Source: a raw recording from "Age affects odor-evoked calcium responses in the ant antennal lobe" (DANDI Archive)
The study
The authors image odour-evoked calcium in the antennal lobe of living clonal raider ants (Ooceraea biroi), asking whether odour coding differs between young, nurse-like workers (about two weeks old) and older, forager-like workers (about two months old). Ants receive general odorants, alarm pheromones or paraffin oil solvent.

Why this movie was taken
It is one of many recordings across ants, ages and odours, not chosen for what it shows. A 61-day-old worker is given the alarm pheromone 4-methyl-3-heptanol (48% in paraffin oil), triggered from 2.4 to 7.4 s. GCaMP6s reports calcium in Orco-positive olfactory sensory axons in the glomeruli. Right antennal lobe, two-photon; up is lateral, right is anterior. Top row: mean of 4 planes 25-70 µm deep; bottom row: mean of 4 planes 85-130 µm deep; glomeruli outside these are missed. Left: fluorescence, contrast set per row. Right: dF/F against the first 3 volumes (dark grey no change, brighter a rise, darker a fall). 40 volumes, 1.21 s apart, 0 to 47.18 s; 0.385 µm per pixel. Planes are aligned in x and y only: depth shifts can cause flicker or lobe-wide mottling, and bleaching, uncorrected, can cause slow dimming.

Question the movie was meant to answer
Does calcium in the antennal lobe change around the odour, and if so where, when and for how long?

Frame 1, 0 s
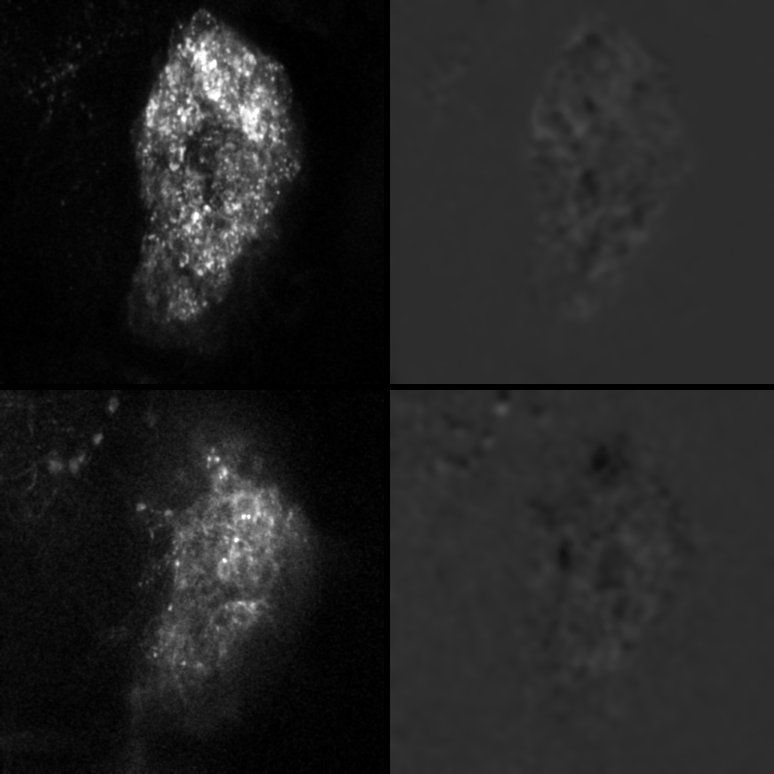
The antennal lobe is the ant's first odour-processing centre. Each olfactory sensory neuron in the antenna sends an axon to one glomerulus, where, in other insects, axons carrying the same receptor converge and pass their signal to projection neurons and local interneurons. Most ant receptors are odorant receptors that need the co-receptor Orco to form an ion channel. When an odorant opens those channels, the neuron spikes, calcium enters its axon terminals through voltage-gated channels and drives transmitter release. GCaMP6s here reports that presynaptic calcium, so it shows the input to the lobe rather than its output. The test is which glomeruli 4-methyl-3-heptanol, an alarm pheromone, recruits in this older, forager-age worker, and for how long.

For now the lobe is at rest, before the odour. The axon terminals already glow with resting fluorescence, densely packed and granular in the superficial planes, especially laterally, and sparser at depth. That brightness reflects reporter level and axon density as well as calcium, so it does not mark active glomeruli. Relative to baseline, no glomerulus-sized region stands out as active. The small dark patches in the deeper lobe fall within the baseline period and are probably slight depth shifts or spontaneous fluctuation.

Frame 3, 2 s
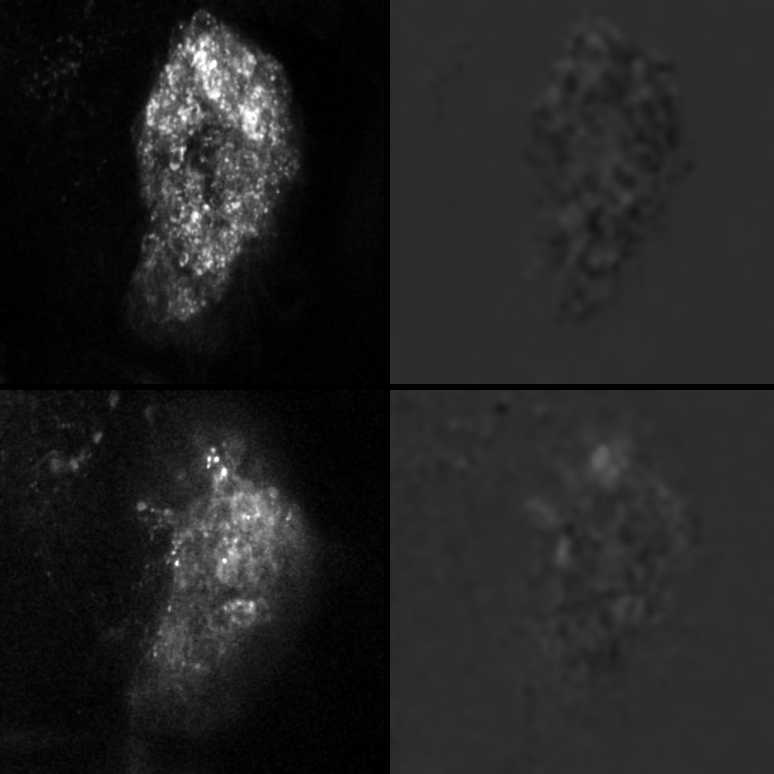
Axon terminals at two sites in the deep lobe brighten in a single volume as the odour is triggered, but this is probably not a response to the pheromone. The lateral tip, about the size of a glomerulus, and a spot on the posterior edge each rise by about 20% of baseline, while a ring-like cluster farther medially gains only a few per cent.

This corrects my first reading. The current volume belongs to the three-volume baseline, so a rise here makes the same sites look dark earlier, which explains the lateral and posterior dark patches at 0 s.

Pheromone would have to reach the antenna, open receptors and drive spikes to the terminals almost at once. The same two sites make the same jump in this ant at the same moment when it is given ethylpyrazine, so the step does not depend on the odour. Tissue settling as scanning starts, or a puff-triggered movement, is a better explanation, since the superficial lobe turns mottled and slightly darker and puncta outside it change too. Continued growth at a fixed site would favour calcium, though the raised baseline will understate it.

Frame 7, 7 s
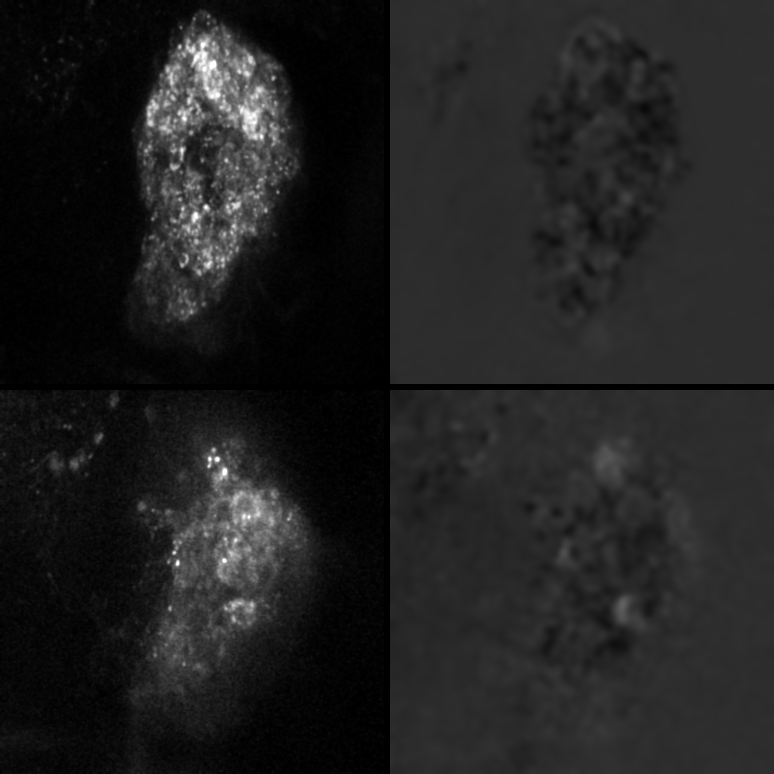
The axon terminals of the ring-like medial cluster begin to brighten at about 6 s, some 3.5 s after the trigger, and this is the first change that looks like an odour response. The ring's posterior rim stays level to 5 s, then stands about 15% above baseline by 7 s, while the rest of the deep lobe keeps a nearly constant pattern. A shift of the whole lobe is therefore a poor explanation for this onset.

GCaMP6s rises within a fraction of a second of strong spiking, so the delay probably lies before the terminals, in the time the pheromone takes to reach the antenna and build up there. In this same ant a glomerulus driven by ethylpyrazine also starts to brighten only at about 7 s.

The lateral-tip patch changes little after 2 s and the posterior spot fades, so both fail the growth test I set. The superficial lobe darkens by about 5% in a mottled pattern, so some movement or bleaching is present. In earlier work on this ant, alarm pheromones activated only a few glomeruli, and a rise confined to one would fit that, but it is still small.

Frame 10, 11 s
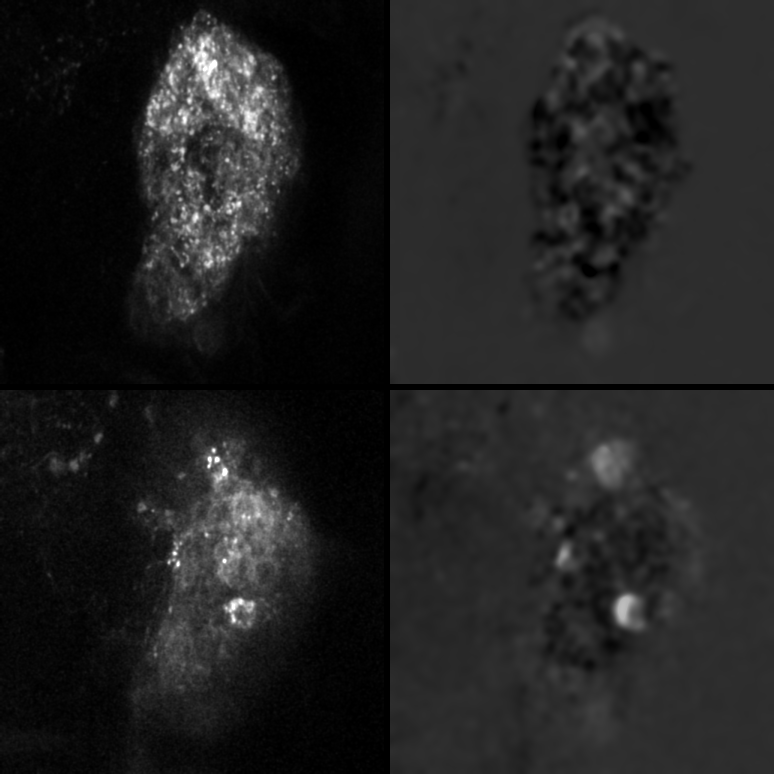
The axon terminals of the medial ring keep brightening for about 4 s after the pulse ends, so calcium is probably still entering them faster than they clear it. The ring's posterior rim stands about 26% above baseline at 8 s and over 60% by 11 s, and its outline sharpens into a closed ring about 12 µm across, a plausible size for a small glomerulus. Pheromone lingering around the antenna or in the sensillar lymph could keep one axon type firing this long, which would fit a sparse alarm code.

Tissue movement is also real in this interval. The superficial mottling deepens in a step between 10 and 11 s, and the deep lobe shifts with it. The ring was already rising before that step, so movement did not start its signal, though it may have added to it. The lateral-tip disc and the posterior spot make most of their gain with the step, which makes them much weaker candidates.

My growth test was therefore too weak on its own, because drift in depth also grows at fixed sites. Recovery of these glomeruli while the mottling persists would favour calcium.

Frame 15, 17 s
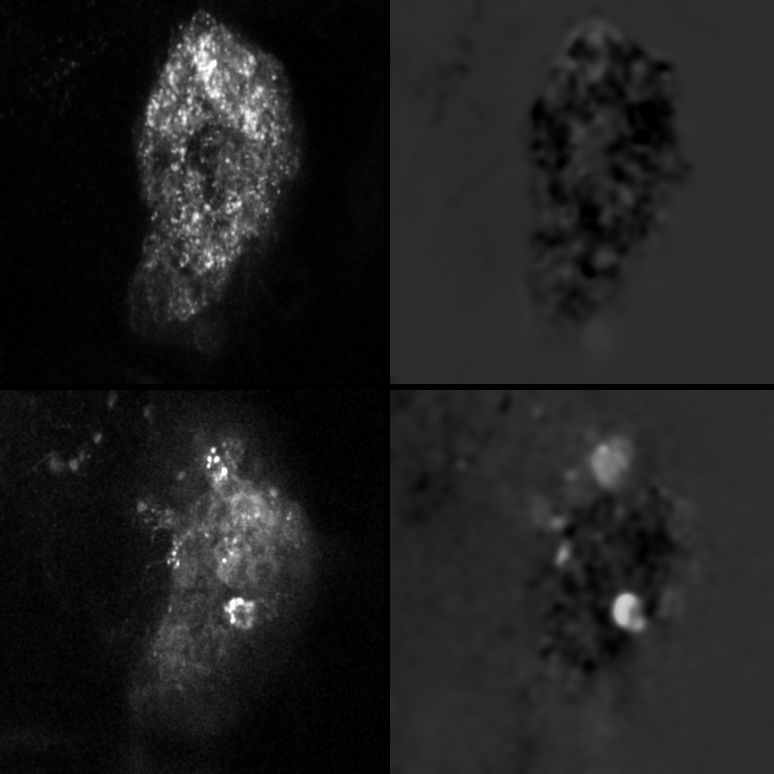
The axon terminals of the medial ring go on brightening nearly 10 s after the pulse, from about 60% to nearly 90% above baseline along the posterior rim. The lateral and medial parts of the rim brighten too, and only the anterior wall does not. The lateral-tip disc only wavers, dipping around 12-13 s, and the posterior spot stays below its 11 s level.

If this is calcium, the sensory neurons must still be firing, because clearance and GCaMP6s decay usually take seconds or less and could not keep a signal climbing. In *Drosophila*, calcium in these terminals adapts only marginally while odour is present, although spiking at the antenna adapts quickly (PMC6581506), so slowly cleared pheromone could sustain it.

Drift is now a weaker rival. Most of the lobe's displacement is over by 11 s, and the superficial pattern then hardly changes, yet the ring gains another quarter of its resting brightness. The surrounding deep lobe and superficial lobe dim slowly by a few per cent, as bleaching or further drift would produce, which is opposite to the ring. A local calcium rise is the likelier reading, but recovery has not been seen.

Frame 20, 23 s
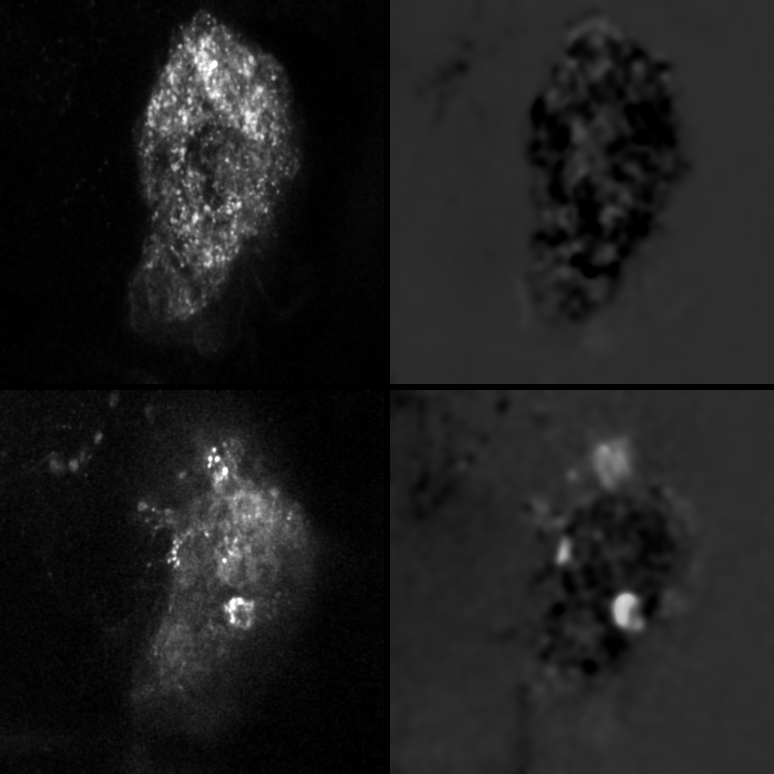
The axon terminals of the medial ring have stopped brightening and now hold a plateau, still without recovery about 16 s after the pulse. Their crescent keeps nearly the same strength and remains open anteriorly. The lateral-tip disc dims until about 21 s and then partly recovers, as it did around 12-13 s, so I read this as wavering rather than a second response. The posterior spot ends somewhat sharper and brighter.

If the ring's signal is calcium, a plateau is easier to explain than a continued climb: residual pheromone, or receptors slow to switch off, could sustain firing so that calcium entry balances clearance. Tissue that has settled at a new depth would also give a plateau.

The surrounding deep lobe and superficial lobe darken a little further while the ring stays level, so a single lobe-wide process cannot easily explain both. That modestly favours something local at the ring, but uneven drift plus bleaching could do the same, and only a return toward baseline would help decide.

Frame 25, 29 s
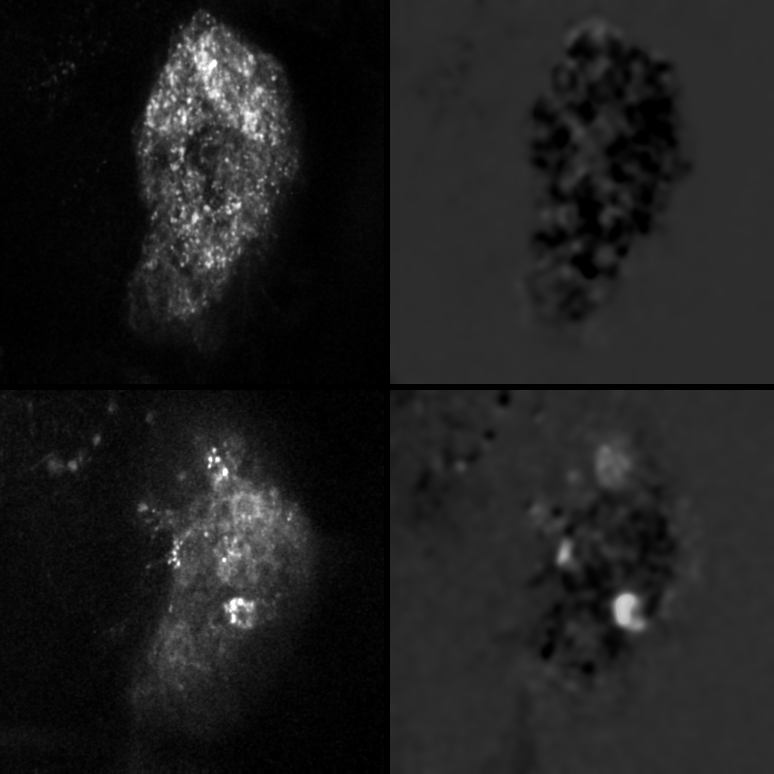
The axon terminals of the medial ring still show no recovery about 22 s after the pulse, while those at the lateral tip lose signal. The ring's crescent stays at nearly the same strength, with its medial end curling slightly farther around the still-open anterior side. The lateral-tip disc fades from about 25 s to a dim patch, and the posterior spot stays roughly level.

If both signals are calcium, the two receptor types behave differently: the lateral axons' firing would be subsiding as pheromone clears or their receptors adapt, while the medial axons keep firing, perhaps through higher sensitivity or slower deactivation.

The lateral fading occurs while the superficial mottling persists, which meets part of my recovery test, but this disc dipped and returned twice before, so only a lasting decline would count. The ring's plateau suits settled tissue as well as sustained firing. Dark tissue anterior to it lightens slightly without weakening the ring, so the two are not tightly coupled.

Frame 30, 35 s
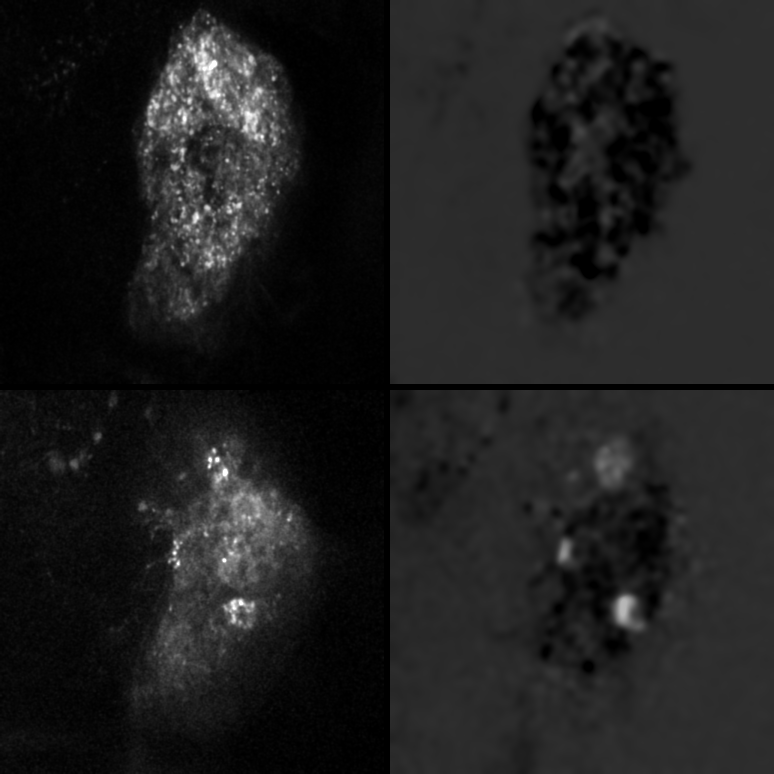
The axon terminals of the medial ring have begun to recover, about 22 s after the pulse. The posterior rim falls steadily from about 90% above baseline at 29 s to about 55% at 35 s, and the lateral and medial parts of the rim dim with it. The lateral-tip disc stays level, and the posterior spot thins a little.

If this is calcium, the medial axons are probably firing less as residual pheromone clears or their receptors shut off, so clearance now outpaces entry. GCaMP6s decay alone could not account for a delay this long.

The superficial mottling persists and the rest of the deep lobe keeps its displaced pattern, so the ring's decline does not come from the lobe returning to its original depth. The ring also keeps its outline and dims in place. Lobe-wide bleaching is too small and would not spare the lateral disc. This meets the recovery test I set for the ring, though a small local shift could still add to the drop and the fall must continue to be convincing.

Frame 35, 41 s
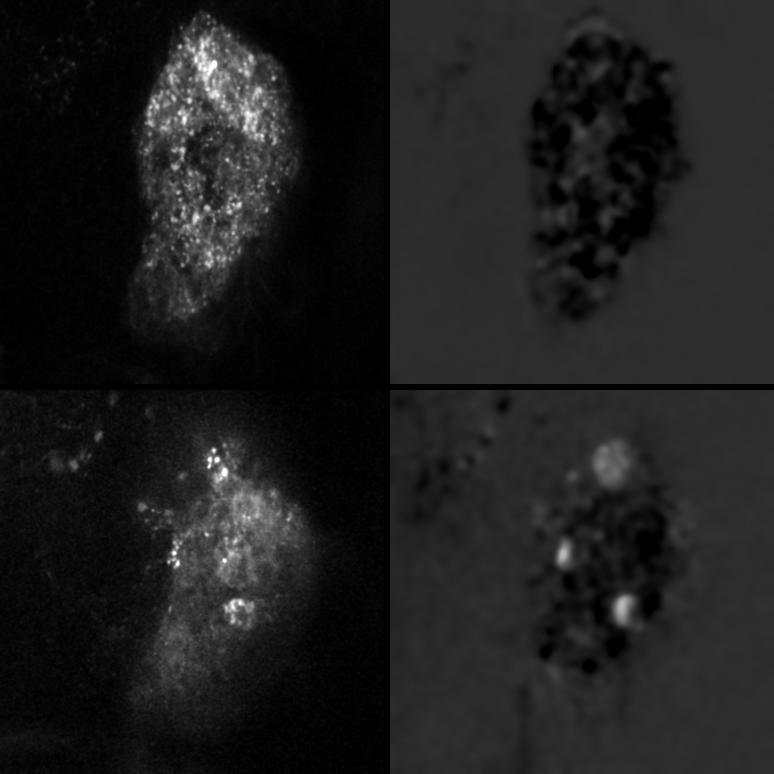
The axon terminals of the medial ring continue to recover, about 34 s after the pulse. After a brief pause at 36-38 s the posterior rim falls to about 45% above baseline at 41 s, half of its peak, and the medial curl is nearly gone. The lateral-tip disc and the posterior spot stay raised and gain slightly.

If the ring's signal is calcium, its axons are slowly falling silent, as expected while pheromone leaves the antenna. This slow course is not unusual here: the glomerulus that ethylpyrazine drives in this same ant has also fallen only to about half its peak at this time.

The lateral fading near 29 s now looks like another dip, so that site fails the test of a lasting decline, and the posterior spot shows none. They are better explained by tissue that moved early and stayed moved. The ring differs, because it declines while the superficial mottling and the rest of the deep lobe stay displaced. Tissue just anterior to it darkens as well, so drift or bleaching may add to the loss, but a local calcium response is now the better explanation.

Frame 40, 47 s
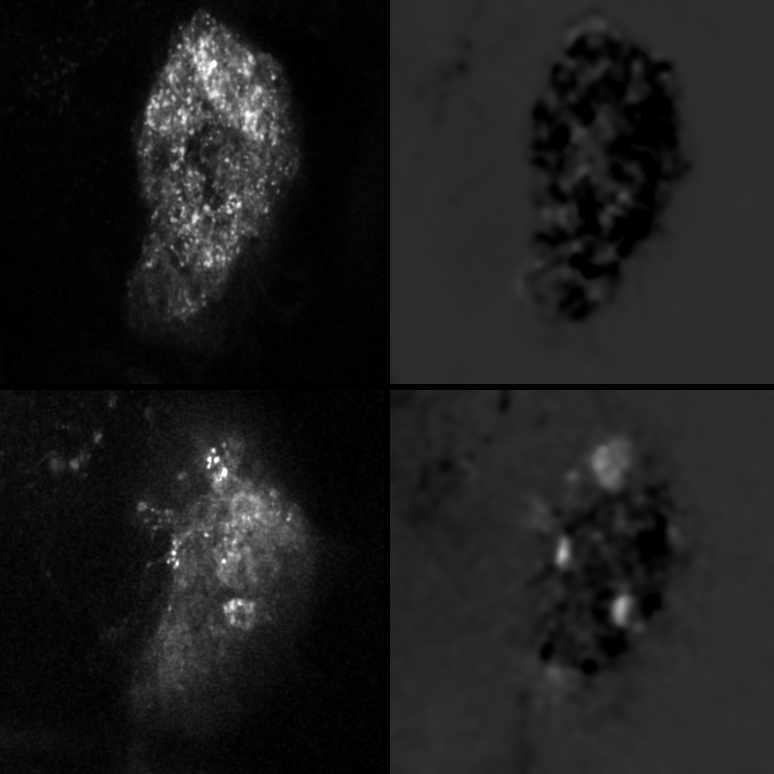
The axon terminals of the medial ring end the recording well on the way back to rest, about 40 s after the pulse. The posterior rim is about a third above baseline, having lost nearly two-thirds of its peak rise. The lateral and medial walls have also dimmed, so the change image keeps only a posterior sliver, although the ring is still whole in the raw fluorescence. The lateral-tip disc and the posterior spot stay raised and share no such decline.

If the ring's signal is calcium, one axon type fired for tens of seconds after a 5 s pulse and then gradually fell quiet, probably as lingering pheromone cleared. The rest of the lobe has stayed at its new position, with the superficial mottling unreversed, so a return of the tissue cannot explain the fall. Slow bleaching takes part of it, since tissue around the ring is 15-20% below baseline.

Overall, one medial glomerulus probably responds to the alarm pheromone, rising from about 6 s, holding a plateau and partly recovering. The lateral and posterior sites are more likely movement. Responding glomeruli could lie outside the imaged planes, and paraffin oil trials are still needed to prove the cause.

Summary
Olfactory sensory neurons carry odour information from the antenna into glomeruli. There, GCaMP6s in Orco-positive axons reports the calcium that drives transmitter release. At 0 s the terminals show only resting fluorescence. The pheromone pulse (2.4-7.4 s) recruits no broad set of glomeruli. A ring of terminals about 12 µm across in the medial deep lobe begins to brighten at about 6 s, climbs past the end of the pulse, and holds a plateau around 17-29 s with its posterior rim about 90% above baseline. It then falls steadily to about a third above baseline at 47 s. The lateral-tip disc and a small spot on the posterior margin step up as the pulse is triggered and again near 11 s, and stay raised. The superficial terminals darken in a mottled pattern, about 15% by 23 s and 20% by 47 s.

The lobe does move, mostly before about 11-17 s, and then stays displaced. The medial ring starts to rise while the rest of the deep lobe is steady, and falls without the lobe moving back, so a local and prolonged calcium response is its likelier cause.

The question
Yes, probably, at one place. Calcium appears to rise in the medial glomerulus-like ring from about 6 s, some 3.5 s after the trigger, peak around 17-29 s and lose nearly two-thirds of its rise by 47 s, without finishing (7, 23, 35 and 47 s). Its posterior, lateral and medial rim brighten in the raw fluorescence too, so this is not just a dF/F artefact. No superficial glomerulus shows a clear response. In another recording of this ant with the same pheromone the same ring brightens from about 7 s, by about 40%, and returns to near baseline.

The lateral-tip disc and posterior spot are not convincing. They jump at the trigger, do the same in this ant with ethylpyrazine, and do not recover.

The delay and long decay do not count against an odour response. With ethylpyrazine this ant shows an anterolateral glomerulus that also starts near 7 s and decays over tens of seconds, and another ant does much the same with 3-hexanone. No solvent trial was available, so I cannot prove that the pheromone itself is the cause.

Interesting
1. The medial axons' signal climbs for about 10 s after the pulse and takes more than 20 s to fall. Since other odours give similarly long responses here, pheromone lingering in the airstream or sensillar lymph is likelier than one unusually slow receptor. *Drosophila* sensory terminals hold their calcium for as long as odour is present (PMC6581506). Confidence is moderate. Measuring odour at the antenna together with single-sensillum recordings and lower doses would test this.

2. The medial glomerulus has bright terminals around a dim core (23 s). Its sensory axons may occupy mainly the rim. In honeybees, axons from one sensillum type also branch mainly in the outer part of glomeruli, while projection-neuron dendrites spread through the whole volume (PMC4148592). I am moderately sure of the ring but not of what fills its core. Synaptic and neuronal labelling with high-resolution imaging would show it.

3. The code may be combinatorial rather than private to the pheromone. The medial ring also brightens by about 40% with ethylpyrazine in this ant, while the anterolateral glomerulus that rises by about 50% with ethylpyrazine shows no rise in either pheromone trial. One receptor type might thus detect both odours and another only one. Confidence is low to moderate, because drift may contribute to the ring's smaller rises. Repeated, interleaved trials of both odours and solvent, with a calcium-insensitive reference fluorophore, would test it.

